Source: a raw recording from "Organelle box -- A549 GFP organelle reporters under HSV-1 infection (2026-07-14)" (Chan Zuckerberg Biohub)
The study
Live A549 human lung adenocarcinoma cells, each well carrying one GFP-tagged organelle marker, are left uninfected or infected with mCherry-tagged herpes simplex virus 1 (HSV-1) at MOI 3 and filmed on a spinning-disk confocal.

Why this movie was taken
It is one of 32 infected fields for this marker (wells C5, D5), alongside 18 uninfected fields (A5, B5), collected to follow organelles during infection; it was not chosen for what it shows. Four panels of one field: top left, GFP-tagged PNPLA2 (lipid droplet marker), maximum projection that may not span the cells' depth; top right, label-free phase, one plane; bottom left, viral mCherry, which fills infected cells, one plane; bottom right, Hoechst (DNA), one plane. Six frames at 0, 3, 6, 9, 12 and 15 h after virus was added; 0.351 µm per pixel. Cells can move, divide or detach unseen between frames. Fluorescence is reduced in size, with gamma 0.7 and fixed contrast; the brightest parts can saturate. Bleaching, drift and focus are uncorrected. Fields of one well may overlap.

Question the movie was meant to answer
Do the PNPLA2-GFP signal, cell shape, nuclei and viral mCherry change over 15 h after virus is added, and if so when and in which cells?

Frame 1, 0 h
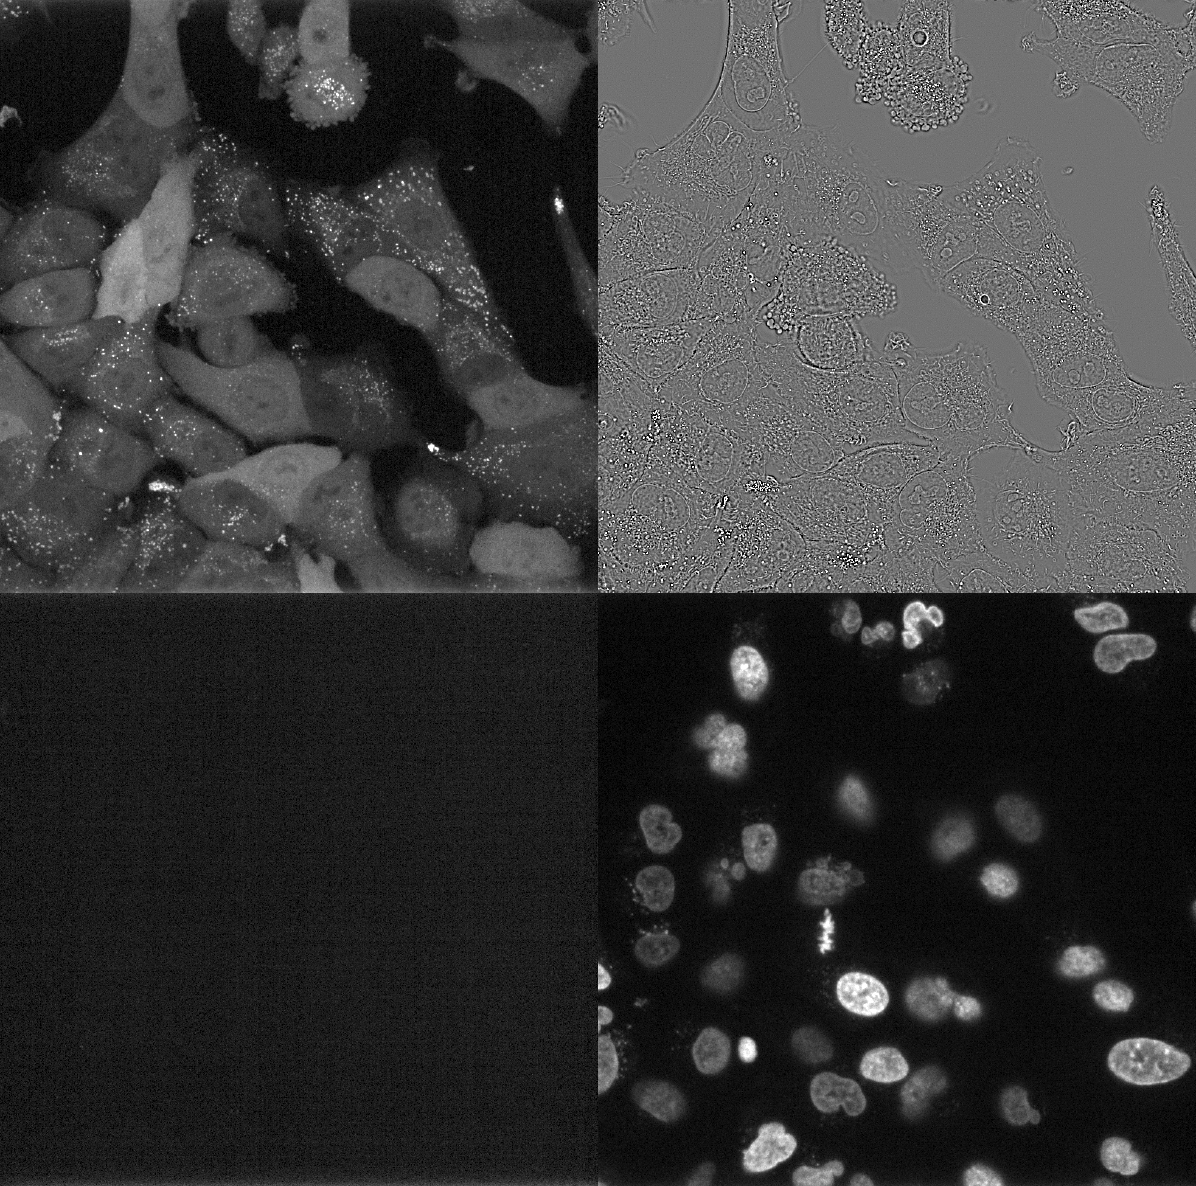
These A549 lung carcinoma cells carry GFP on PNPLA2 (also called ATGL), the lipase that starts triglyceride breakdown on lipid droplets and so releases fatty acids for energy and membrane synthesis. In other work the enzyme reaches droplets from the early secretory pathway, by a route that needs the Arf1 activator GBF1 and the COPI coat (PMC3138737). The bright puncta clustered in many cells' cytoplasm are probably droplet-bound enzyme, and the diffuse haze is probably enzyme not on droplets. Neighbours differ widely: some cells are bright and nearly smooth, others dim and densely dotted, which suggests unequal expression and lipid stores before any viral effect.

HSV-1 delivers its genome to the nucleus, where it is transcribed and replicated. Viral mCherry will therefore report when each cell begins expressing viral genes, and the experiment asks whether droplets, cell shape and chromatin change with it.

At 0 h no cell shows mCherry above background, as expected before viral expression. Most cells are spread and touching, with intact, often lobed nuclei, and one rounded cell holds a compact metaphase plate, so the population is still cycling. The culture is not uniformly healthy, though: a cluster at the upper edge and the cell beside the mitotic one have heavily beaded, blebbed margins, several nuclei are lobed or accompanied by fragments, and a small, intensely Hoechst-bright body low in the monolayer may be a dying nucleus. Similar fragmented and condensed nuclei occur in uninfected fields at 0 h. These features predate viral expression and should not later be credited to infection.

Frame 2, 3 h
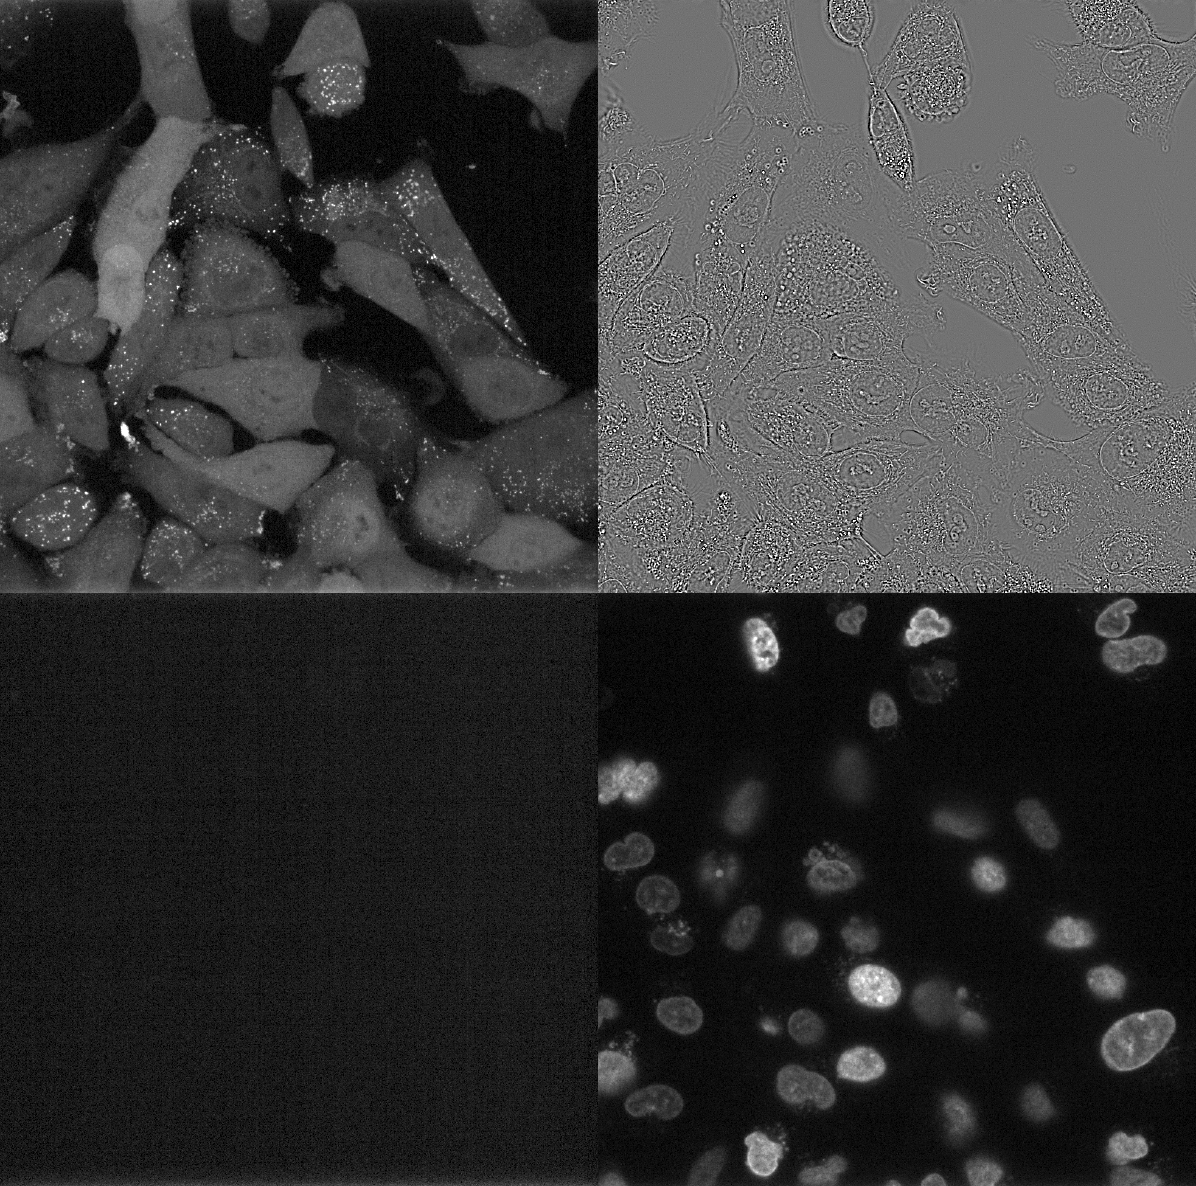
The culture is still growing and moving, with no detectable viral expression. The metaphase cell has finished mitosis: its plate is replaced by two similar, decondensed nuclei on either side of the old plate position, in two daughters that have spread among their neighbours. Other cells have migrated and changed shape, including a bright PNPLA2 cell that is now long and stretched toward the cell above it.

No cell shows mCherry. In other work on HSV-1 carrying an mCherry reporter, most cells first became detectable between about 1.7 and 5 h, and onset differed between cells by more than 3 h (PMC5671993). Genomes may therefore already be in nuclei here, with reporter protein too scarce or immature to see.

PNPLA2 stays a mix of puncta and haze, with no shared shift across cells, so lipase distribution shows no population-wide response yet.

Blebbing has partly reversed. In the upper cluster most members now have smooth outlines, two of them as spindles joined by a thin strand, while the lower, densely dotted cell is still beaded. The blebbed cell above the mitotic one keeps its beaded margin and the small DNA bodies beside its nucleus, so whatever stresses it is persistent but has not killed it.

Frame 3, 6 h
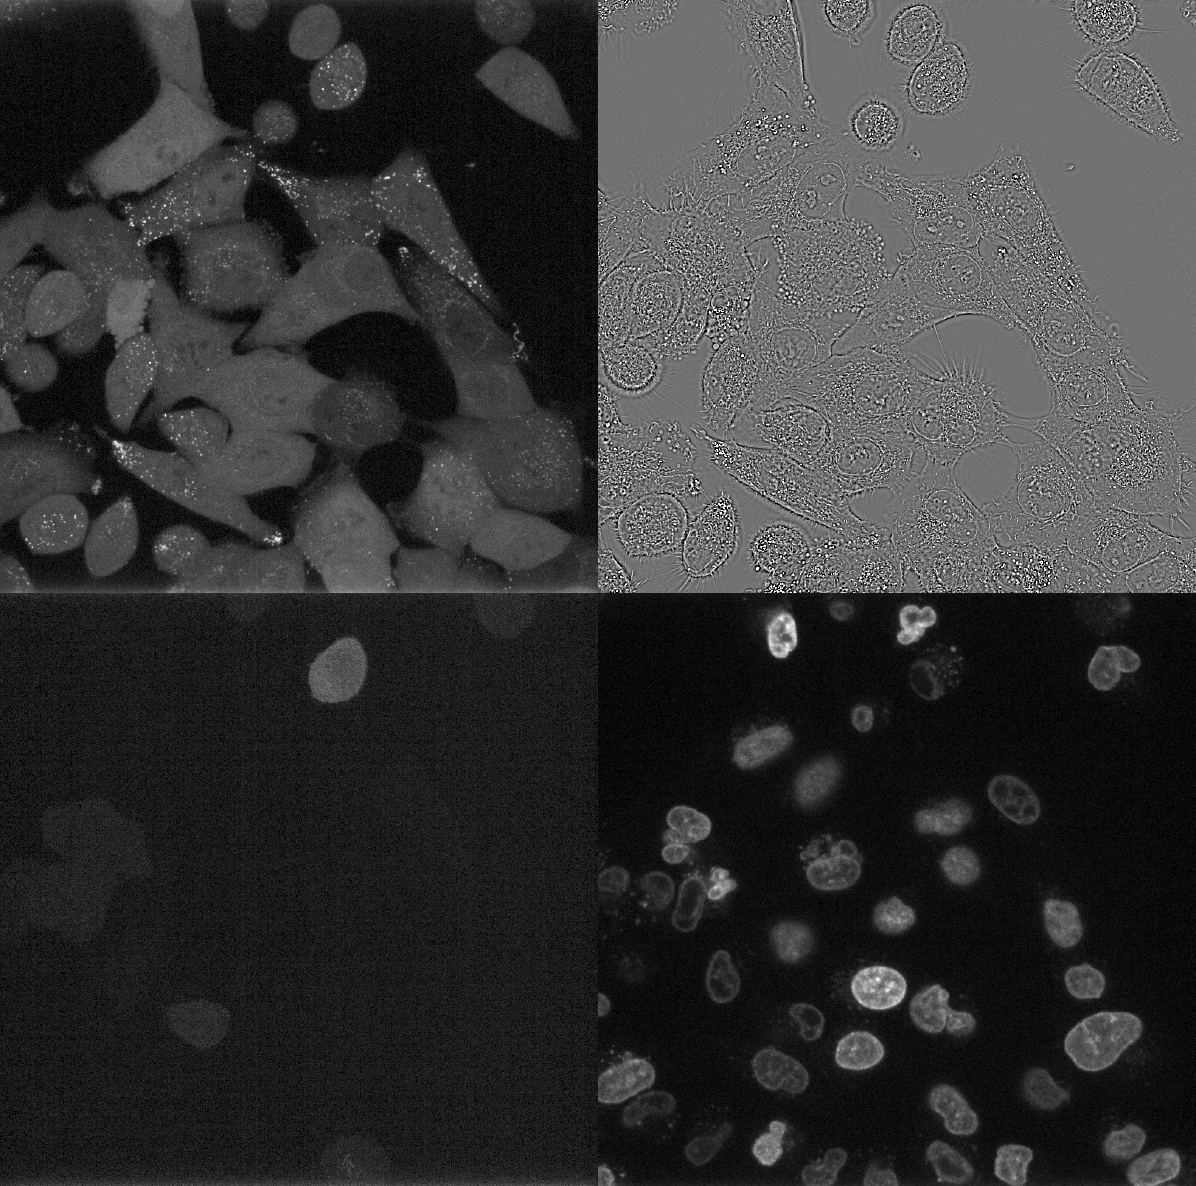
Viral gene expression has now become detectable, and it is very uneven between cells. mCherry is clearly bright in one rounded cell of the upper pair, weaker in a compact cell low in the monolayer, and barely above background in a few others, including an adjoining group at one side. Different genome doses or delays before transcription could explain this spread.

The two clearest expressors have dim nuclei with Hoechst mostly at the rim. Viral replication compartments are known to push chromatin outward (PMC6832731), but the brightest cell's nucleus was already dim and accompanied by specks at 0 and 3 h, and better focus now sharpens many rims.

Cells are also losing adhesion: several spread or spindle-shaped cells have rounded, some trailing fine retraction fibres, and gaps have opened in the sheet. Many of these show no mCherry. Uninfected fields keep spreading and filling their gaps over the same 6 h, so infection still below detection is a likelier cause than general culture stress, though not proven for any one cell.

PNPLA2 remains punctate in the brightest expressor, with no shared redistribution, so viral expression has not cleared the lipase from its puncta there.

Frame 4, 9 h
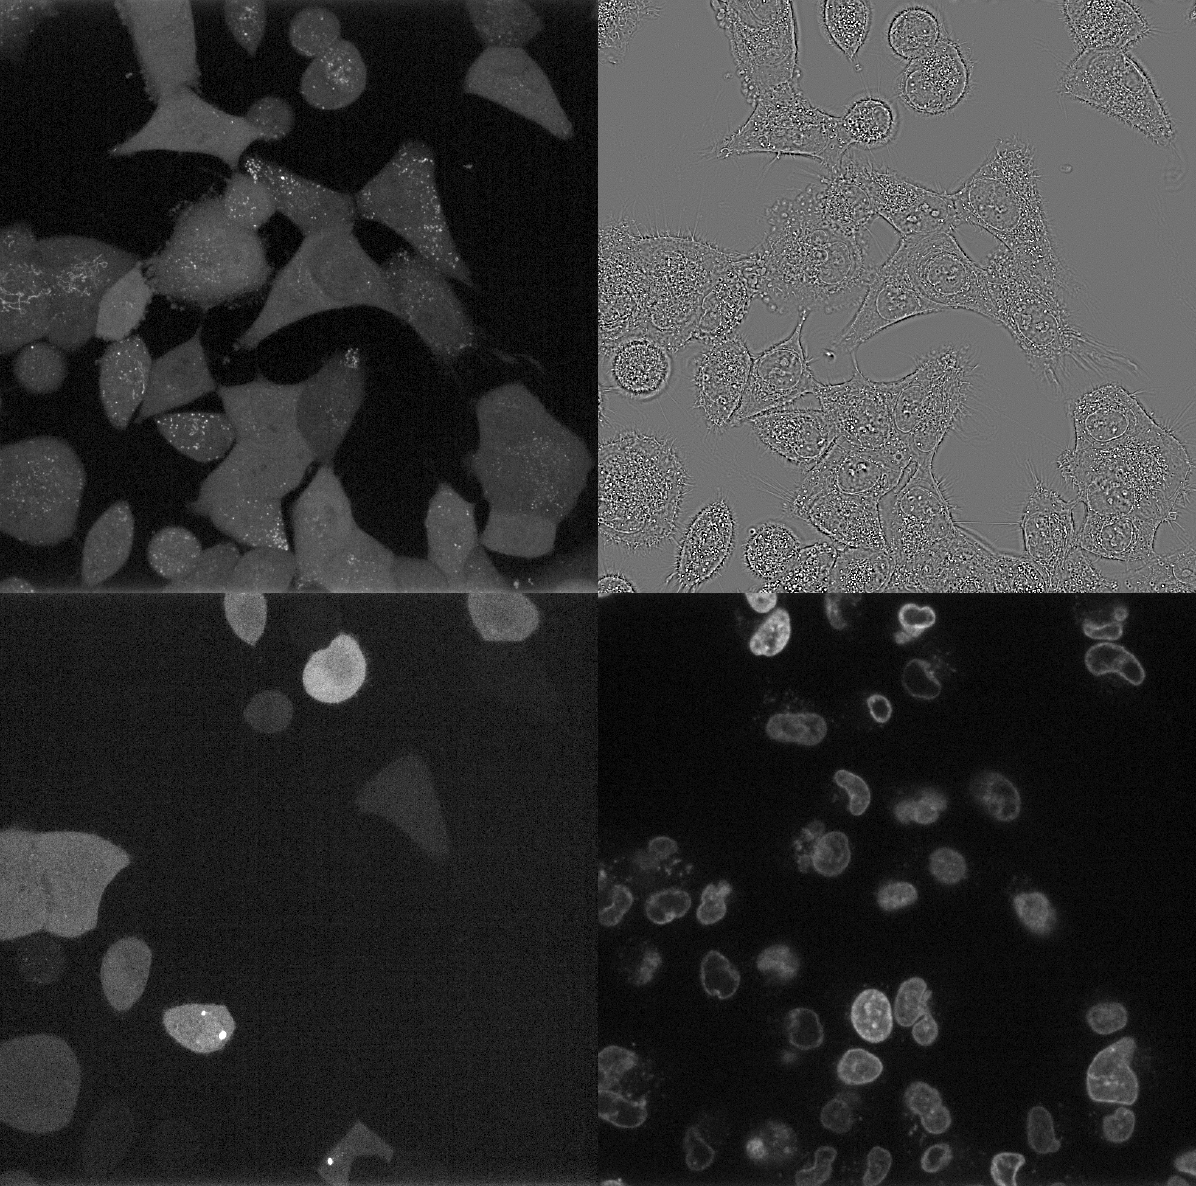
Viral expression has now spread through much of the population. The two clear expressors at 6 h are brighter, and the faint adjoining group at the left edge is now unmistakably mCherry-positive. Several other compact or rounded cells have joined them, while a spread cell in the upper monolayer is only starting. Two expressors also hold intense mCherry spots, perhaps reporter or viral protein aggregates.

PNPLA2 has changed form in the left-edge group: a branching, thread-like network appears among its puncta, with shorter threads in a neighbouring expressor. Uninfected fields show fine perinuclear strands and occasional short threads, but no network this extensive was seen. The lipase may have moved onto tubular membranes such as ER, Golgi or mitochondria, but other expressors remain punctate. Formerly distinct cells there now share a nearly even PNPLA2 haze and mCherry level, including an oval cell that was clearly brighter in PNPLA2 than its neighbours at 6 h. That levelling favours local fusion with mixing of cytoplasm, although a partial seam still divides the mass and changed overlap could contribute.

Several expressors have rim-weighted Hoechst while many mCherry-negative nuclei stay filled, strengthening the case for virus-driven chromatin margination. Gaps have widened even between mCherry-negative cells, so retraction does not simply track detectable expression.

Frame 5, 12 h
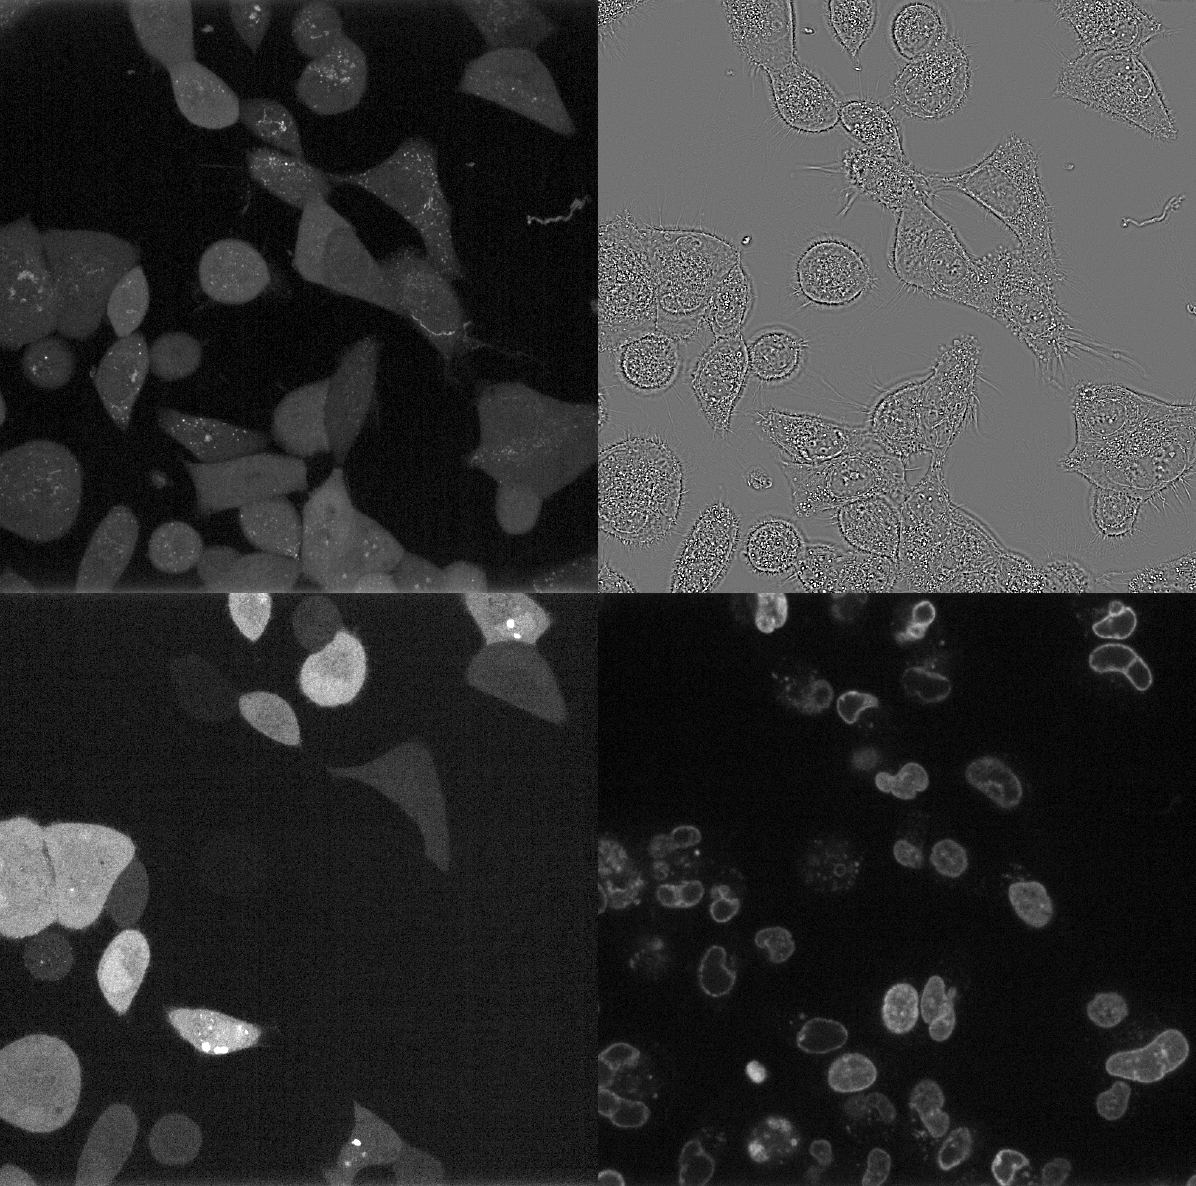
Infection is deepening in early expressors while new cells enter detectable expression. mCherry rises sharply in the left-edge group and its spindle-shaped neighbour, and more bright spots fill the compact cell that already had them. The small cell beneath the upper pair brightens, while the pair's dimmer member and the lower cell of the upper-right pair are now clearly positive. That last cell already had rim-weighted Hoechst at 9 h and now has a hollower nucleus, so chromatin margination can precede obvious mCherry.

Rounding also seems to come early: the spread cell near the top and probably the large blebbed one have contracted while barely expressing, so some earlier "negative" rounding may have been early infection.

PNPLA2's network in the left-edge group has condensed into clumps, while short threads appear in the small newly bright cell, the weakly positive triangular one and the large rounded lower-left expressor. The reorganisation may be transient, perhaps reflecting membrane remodelling. The seam in the left-edge group is now clear and separates two bodies, each with several nuclei or nuclear lobes, so any fusion there was partial.

Lower in the monolayer, a shrunken remnant with dense Hoechst lies alone in a gap. A similar dense nuclear body sat nearby at 0 h and, blurred, at 3 and 9 h, so this cell may have died before viral expression.

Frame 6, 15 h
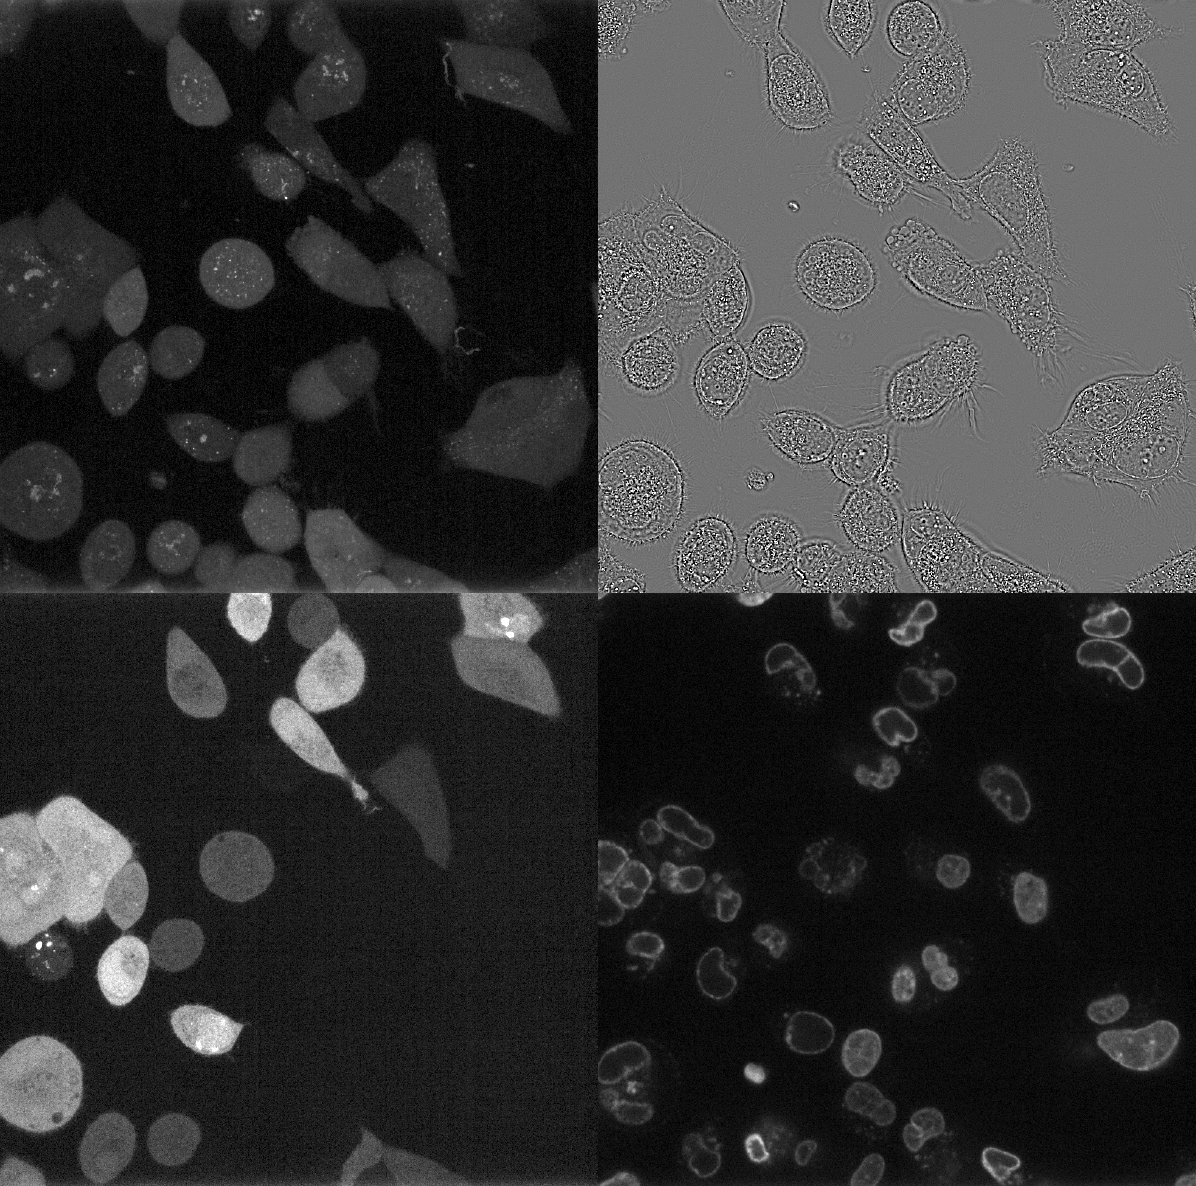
Infection keeps recruiting new cells, and the 12 h suspicion that rounding can precede detectable expression is borne out. The large round central cell and the contracted cell near the top, barely positive before, now clearly express mCherry, and the latter's nucleus is now rim-weighted. A small round cell beside the spindle-shaped expressor, already rounded but dark at 12 h, has also switched on. The small cell beneath the upper pair has brightened again while stretching into a tailed shape. Progress is uneven: the triangular cell stays weak, and a small round cell below the left-edge group has gained intense mCherry spots while its diffuse signal stays low.

PNPLA2 reorganisation has spread. The short threads of the large lower-left expressor are now branched clumps, threads and clumps replace mostly separate puncta in its two smaller neighbours, and clumps gather centrally in the lower upper-right cell, while the triangular cell is again mostly punctate. Some of these cells have only modest mCherry, so the change does not require high reporter levels. Clustered droplets or lipase on remodelled membranes could explain it. The PNPLA2 haze of the strongest expressors has fallen to roughly half to two-thirds of its 6 h level, more than in mCherry-negative neighbours.

More mCherry-negative cells have rounded or retracted, with nuclei still largely filled. Uninfected fields stay spread at this time, so these cells are probably early infected or responding to infected neighbours. The right-hand island remains spread and negative, perhaps uninfected or delayed.

